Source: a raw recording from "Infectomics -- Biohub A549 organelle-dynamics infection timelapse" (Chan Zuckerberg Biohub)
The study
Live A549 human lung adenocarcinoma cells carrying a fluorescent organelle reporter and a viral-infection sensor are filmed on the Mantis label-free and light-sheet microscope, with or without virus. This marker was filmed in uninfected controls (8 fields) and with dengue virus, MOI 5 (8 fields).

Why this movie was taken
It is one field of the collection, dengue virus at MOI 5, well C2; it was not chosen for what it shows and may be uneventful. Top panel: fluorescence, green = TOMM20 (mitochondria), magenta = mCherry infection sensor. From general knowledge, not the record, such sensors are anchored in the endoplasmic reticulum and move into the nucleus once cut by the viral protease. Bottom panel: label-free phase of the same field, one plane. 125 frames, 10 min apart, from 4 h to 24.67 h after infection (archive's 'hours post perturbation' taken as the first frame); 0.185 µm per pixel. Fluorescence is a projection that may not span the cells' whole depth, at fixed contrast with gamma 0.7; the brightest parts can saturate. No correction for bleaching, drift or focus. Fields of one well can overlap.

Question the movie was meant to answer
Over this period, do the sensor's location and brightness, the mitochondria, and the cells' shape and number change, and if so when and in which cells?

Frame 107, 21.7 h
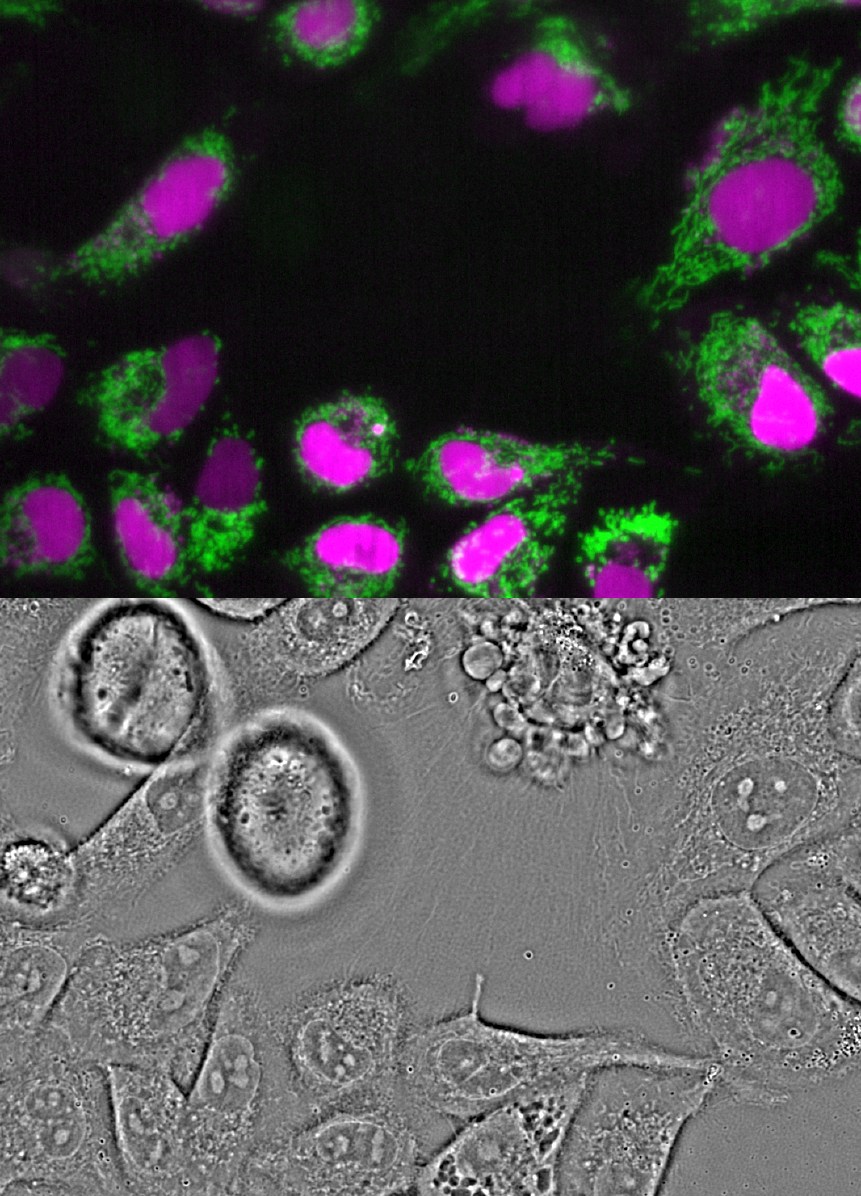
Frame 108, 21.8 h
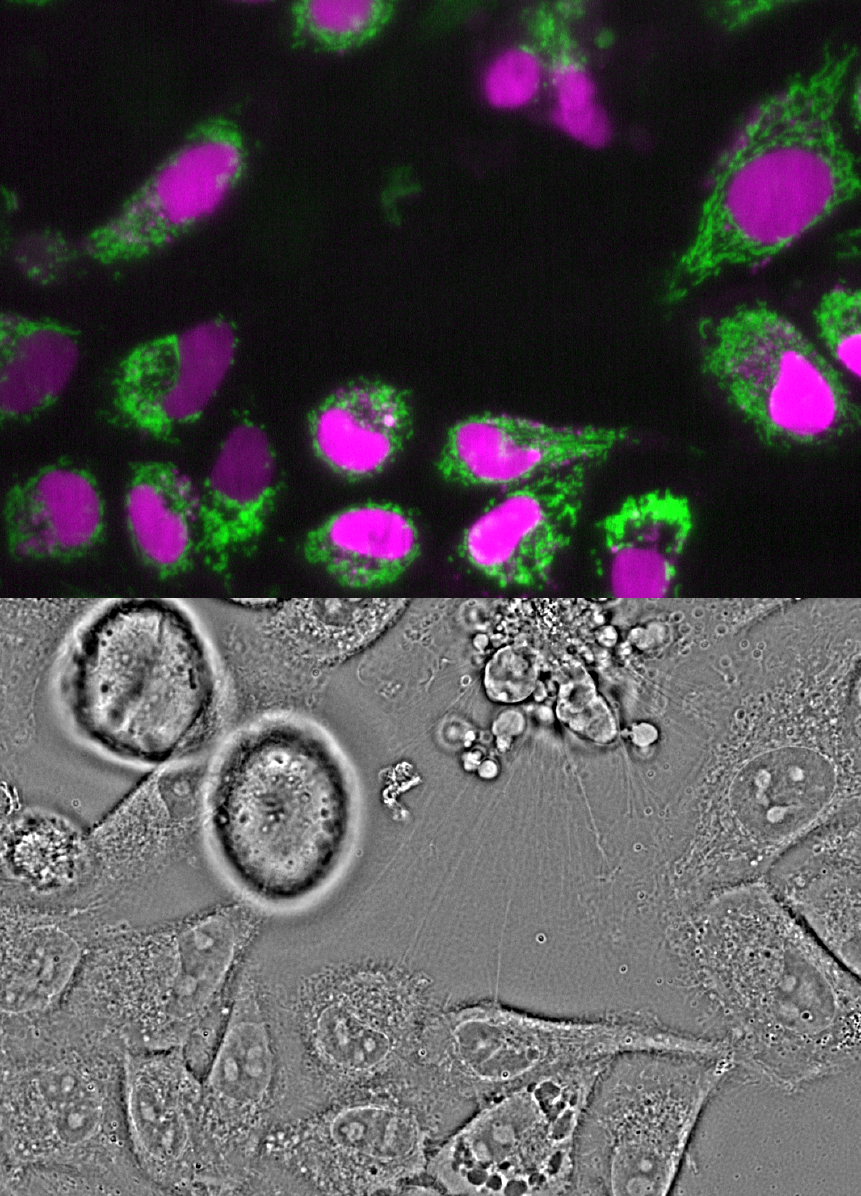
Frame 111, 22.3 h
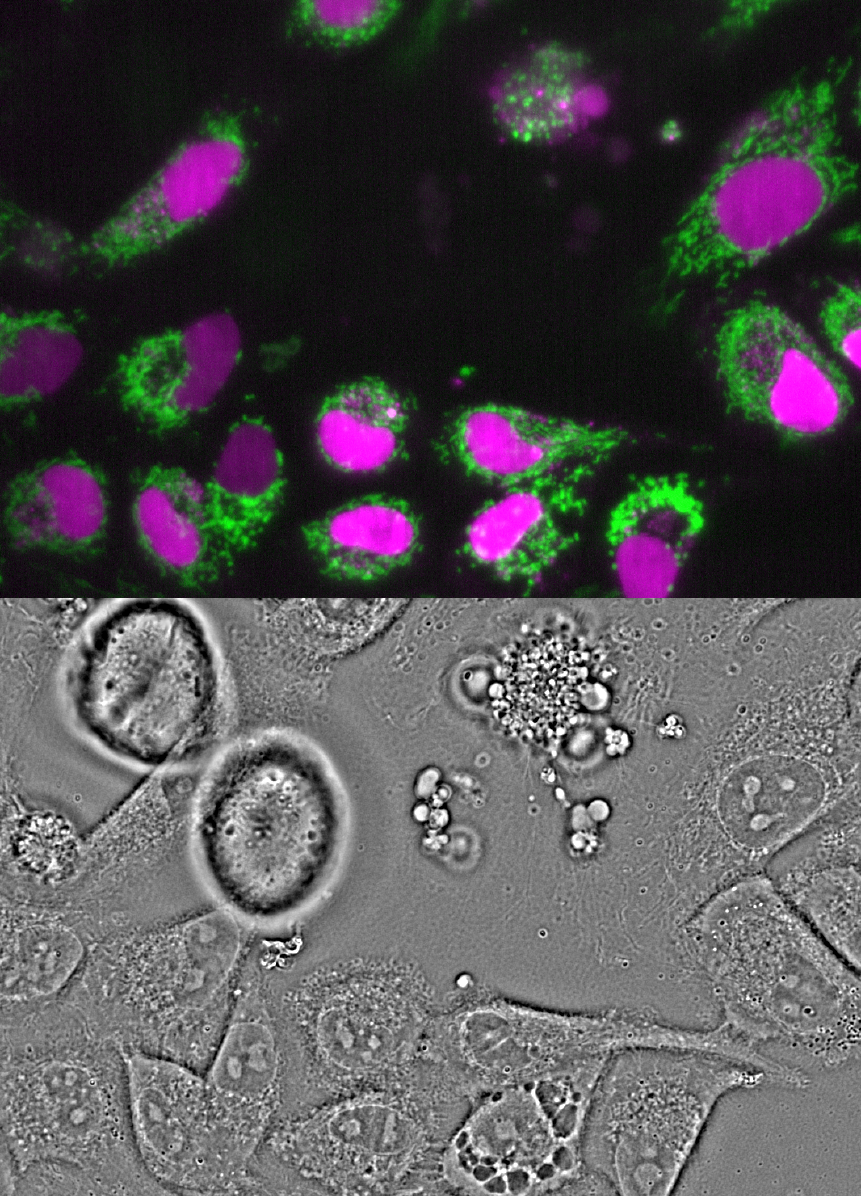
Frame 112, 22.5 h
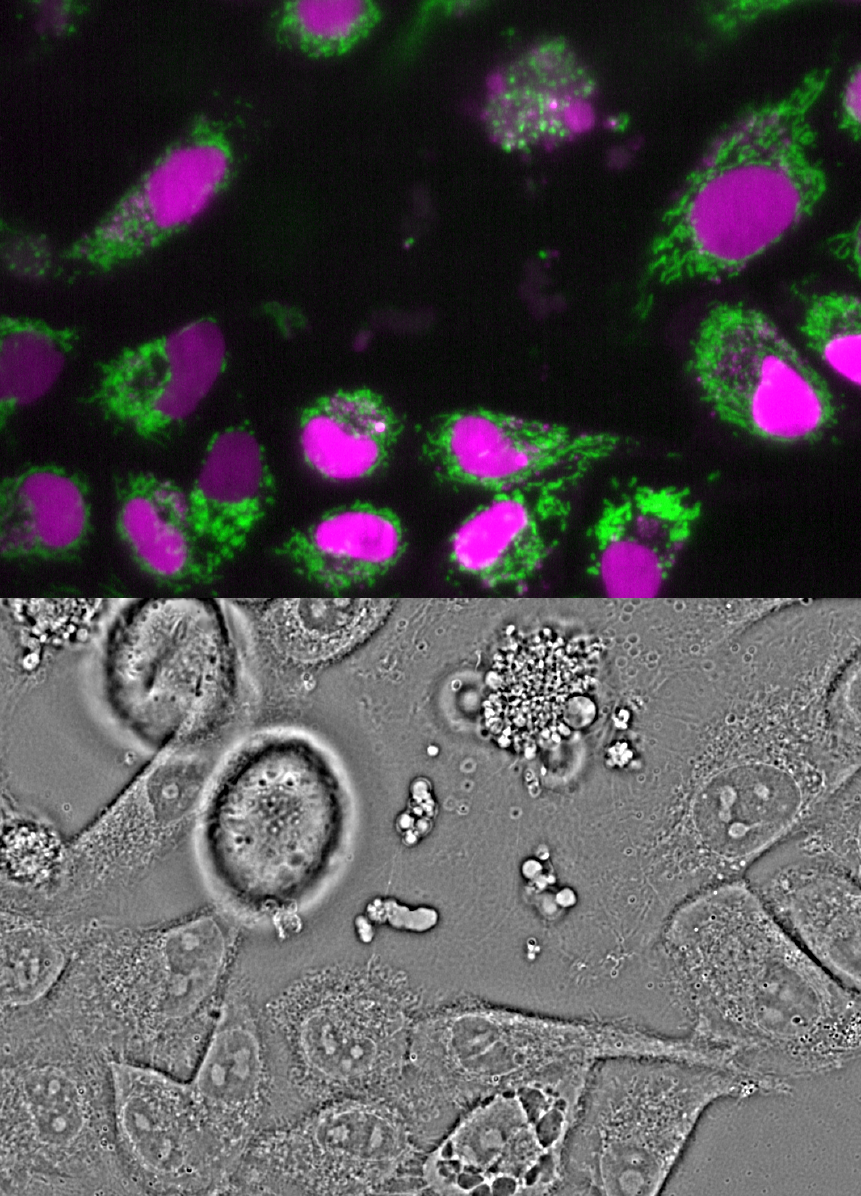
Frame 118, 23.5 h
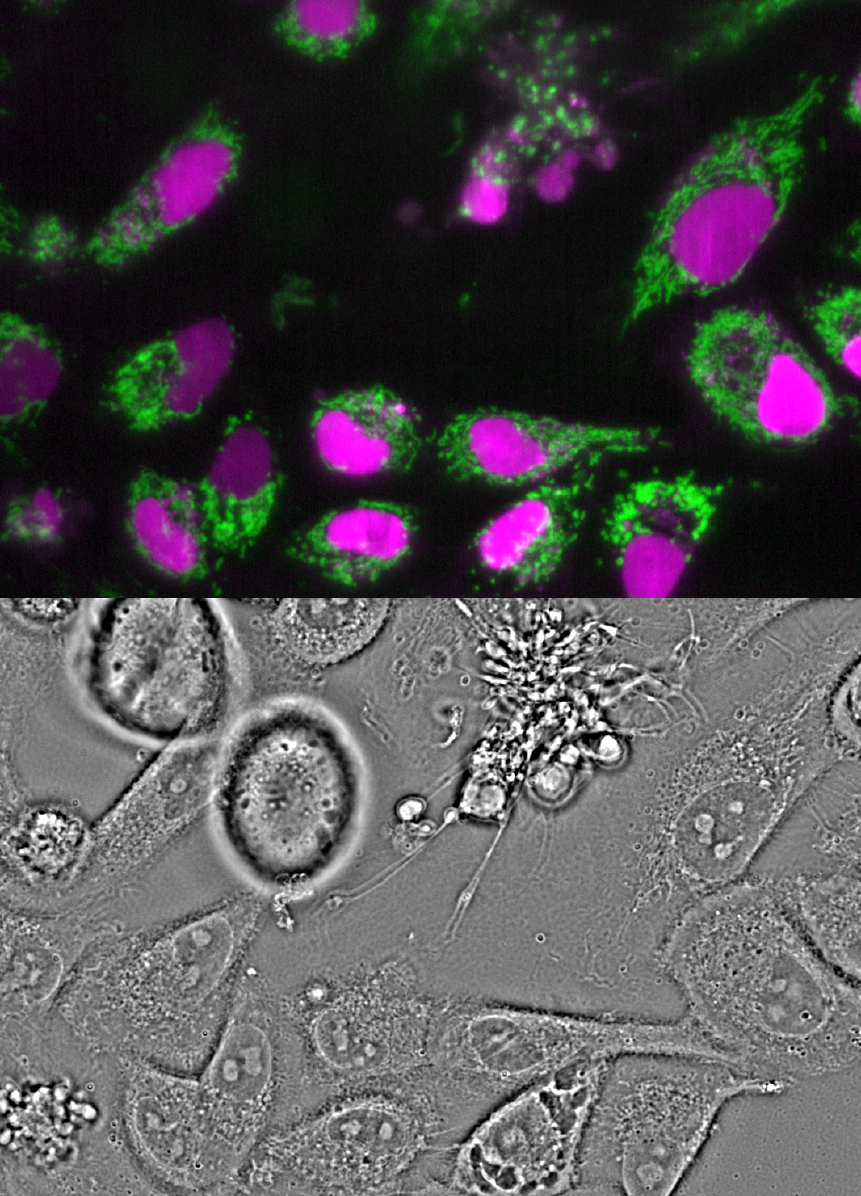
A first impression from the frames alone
Massive vacuolation that partly recedes without killing the cell. Seen: small vesicles appear around 20.3 h, enlarge to several micrometres and pack round the nucleus by 22.3 h, then become fewer and paler by 24.7 h. The nucleus keeps its mCherry, mitochondria stay short and squeezed between vacuoles, and the cell neither blebs nor detaches. Established: Zika virus can cause ER-derived, paraptosis-like vacuolation, and macropinocytic swelling can look similar. Inference: this may be a separate outcome from the blebbing collapses in the same field. Partial reversal is unexpected if vacuolation is a terminal step.

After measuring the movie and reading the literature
Dengue-exposed cells fill with vacuoles without dying
In one well given dengue virus, five filmed lung cells suddenly filled with fluid-looking bubbles about 18-24 hours after infection and none died before filming ended, but only one of them clearly lost most of its bubbles again.

What cannot be tested comes first: no organelle marker, viability dye, z-stack, second affected dengue well or later frames exist, so the source of the vacuoles, their cause and the cells' final fate are open.

What is seen. Five cells in three fields of well C2 filled abruptly with large, sharply walled, dark vacuoles between 18 and 24 h. All five had sensor in the nucleus. None blebbed or detached before filming ended, but only two were followed for four hours or more.

The cell named in the finding is one of these two. It is a daughter of an early division, vacuolates from 20.3 h, and is still attached 4.3 h later. Its 'recession' is not established: vacuoles become fewer and larger, while their rough area goes 81, 68, 72, 60, 99, 61 um2. Nuclear texture changes at the same time, so fusion and a change in focus or cell height suffice.

The other is at the left edge of field_C_2_001001. It foams at 18.5-20 h and keeps two or three vacuoles by 23 h. Segmented area rises from a background of 38-65 um2 to 160 and returns to 60-86. Nucleoli remain recognisable, though nuclear contrast drops somewhat, so a z-stack would still be needed. The cell stays spread for six hours after onset, with mitochondria that look long. Clear reversal is therefore one cell of five.

Against a benign reading, a cell in field_C_2_000000 that carried smaller vacuoles for over 14 h collapsed. Against a dengue cause, the dengue field from well B2 showed no such cell, although it lacks the sensor and its infection cannot be read. For a dengue link, two uninfected fields showed none at 18 sampled frames each and keep the sensor out of the nucleus. Automatic counting did not support the difference, because it failed to separate B2 from C2.

The low phase, rapid swelling and fusion suggest watery endolysosomes or macropinosomes (inference). ER dilation, as reported for Zika with death following, is not excluded. The nearest opened paper is BK polyomavirus, with transient endolysosomal vacuoles and no gross damage; dengue vacuolates blood cells. What is left as new is one followed A549 cell that gained and lost vacuoles after dengue exposure. The record reports nothing of this and has no paper.

Verdict: vacuolation without death before movie end, confirmed in five cells of one well; reversal not established in the named cell, clear in one other; dengue and ER attributions untested.

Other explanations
1. ER-derived, paraptosis-like vacuoles as reported for Zika: about 35%. For: a flavivirus, replication on ER, time-lapse precedent. Against: reported as ending in death; here none in 5 cells, but follow-up is short for 3, and one cell reverses. Not excluded.
2. Methuosis or macropinocytosis of A549 cells, inducible by a drug without virus (PMC9267113, abstract): overlaps the lead as to organelle. Against its being spontaneous: none seen in 2 control fields.
3. Well, medium, light, sensor-line or dead-neighbour effect in C2: about 30-35% as the cause. For: 1 of 2 dengue wells. Against: sensor-carrying B3 controls show none, but they are another well with little death.
4. Focus or cell-height change in a single phase plane: rejected as the source of the vacuoles (mitochondria are displaced in the separate fluorescence channel). Not excluded for 'paler and fewer' in the main cell, where nucleus texture changes. Less likely for the C2_001001 loss, since nucleoli stay recognisable, but its nuclear contrast also drops, so not ruled out without a z-stack.
5. Lipid droplets: unlikely; vacuoles are dark in phase, where nucleoli are bright.
6. Early stage of blebbing collapse: 0 of 5 abrupt cells collapsed in view. One cell in field_C_2_000000 with smaller vacuoles from at least frame 30 collapsed between 118 and 120. Later death remains open.

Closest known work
NEAREST OPENED: PMC11581322 (passages), BK polyomavirus: transient vacuoles in a fraction of kidney cells, hardly any left at 48 h, no gross damage; endolysosomal (Rab7, Lamp1, dextran). Same: virus-associated, transient, survivable. Differs: DNA virus, very high dose, early wave within hours of entry, population images rather than one followed cell in the passages read.
PMC6971992 (opened at passages), review: Zika, ER-derived vacuoles by time-lapse and EM, ending in paraptosis-like death (citing Monel 2017, PMC5470047, not opened). Same: flavivirus, massive vacuoles. Differs: Zika, death.
PMC7508361 (opened at passages): Zika in myoblasts, vacuolation, paraptosis-like; no reversal in the passages read.
PMC8121593 (opened at passages): dengue in whole blood, vacuolated mononuclear cells 83% vs 24% mock at 24 h, linked to TNF. Same: dengue. Differs: fixed blood cells.
PMC9640912 (opened at passages): dengue reporter in U2OS, nuclear signal from about 8 h, ER expansion; vacuoles not found by word search.
PMC9267113 (abstract): Jaspine B vacuolation in A549, no virus. PMC10803372 (abstract): rapid reversible endolysosomal vacuolation by drug, no virus.
LEFT AS NEW: one dengue-exposed A549 cell followed through onset and loss of vacuoles, and survival of 5 of 5 to movie end. Vacuolation, its reversibility and its link to dengue are each known separately.

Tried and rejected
Went against the reading or failed:
- Two field-wide detectors do not separate fields. Maximum cluster: main 13, C2_000000 15, C2_001001 14, but B2 13; controls 8 and 4. They also mark granules, nuclei, edges and dead cells and only partly catch the known foams. In a check B2 gave the highest counts. No frequency is claimed from them.
- Absence in B3 and B2 rests on my eye at 18 frames each. The six-frame sheets showed the C2 foams at the same scale, so they work as a check; sheets in a check are smaller and had no C2 frame for comparison. A short episode between sampled frames could be missed, mainly between frames 1 and 90.
- Cell-level segmentation: background 38-65 um2 in the C2_001001 cell and up to 45 um2 in the main cell; no clear fall in the main cell.
- Nuclear texture changed in both cells, against a fixed focus; the edge-cell nuclear mask ranged 1270-4513 px.
- mCherry trend in the main cell is unreadable (saturation).
- Mitochondrial length was judged by eye only.
- Estimated frame shifts of up to 9 px over the four intervals tested cannot create vacuoles.
- Small dark dots in one B2 cell are far smaller and not counted.
Processing: phase is one plane and looks band-passed, so wide vacuoles may look paler with no loss (inference). Fluorescence is a projection at gamma 0.7: it cannot show depth, but averaging would hide dark voids rather than create them. No duplicated or spliced frames were noticed in the sequences viewed; this was not tested.

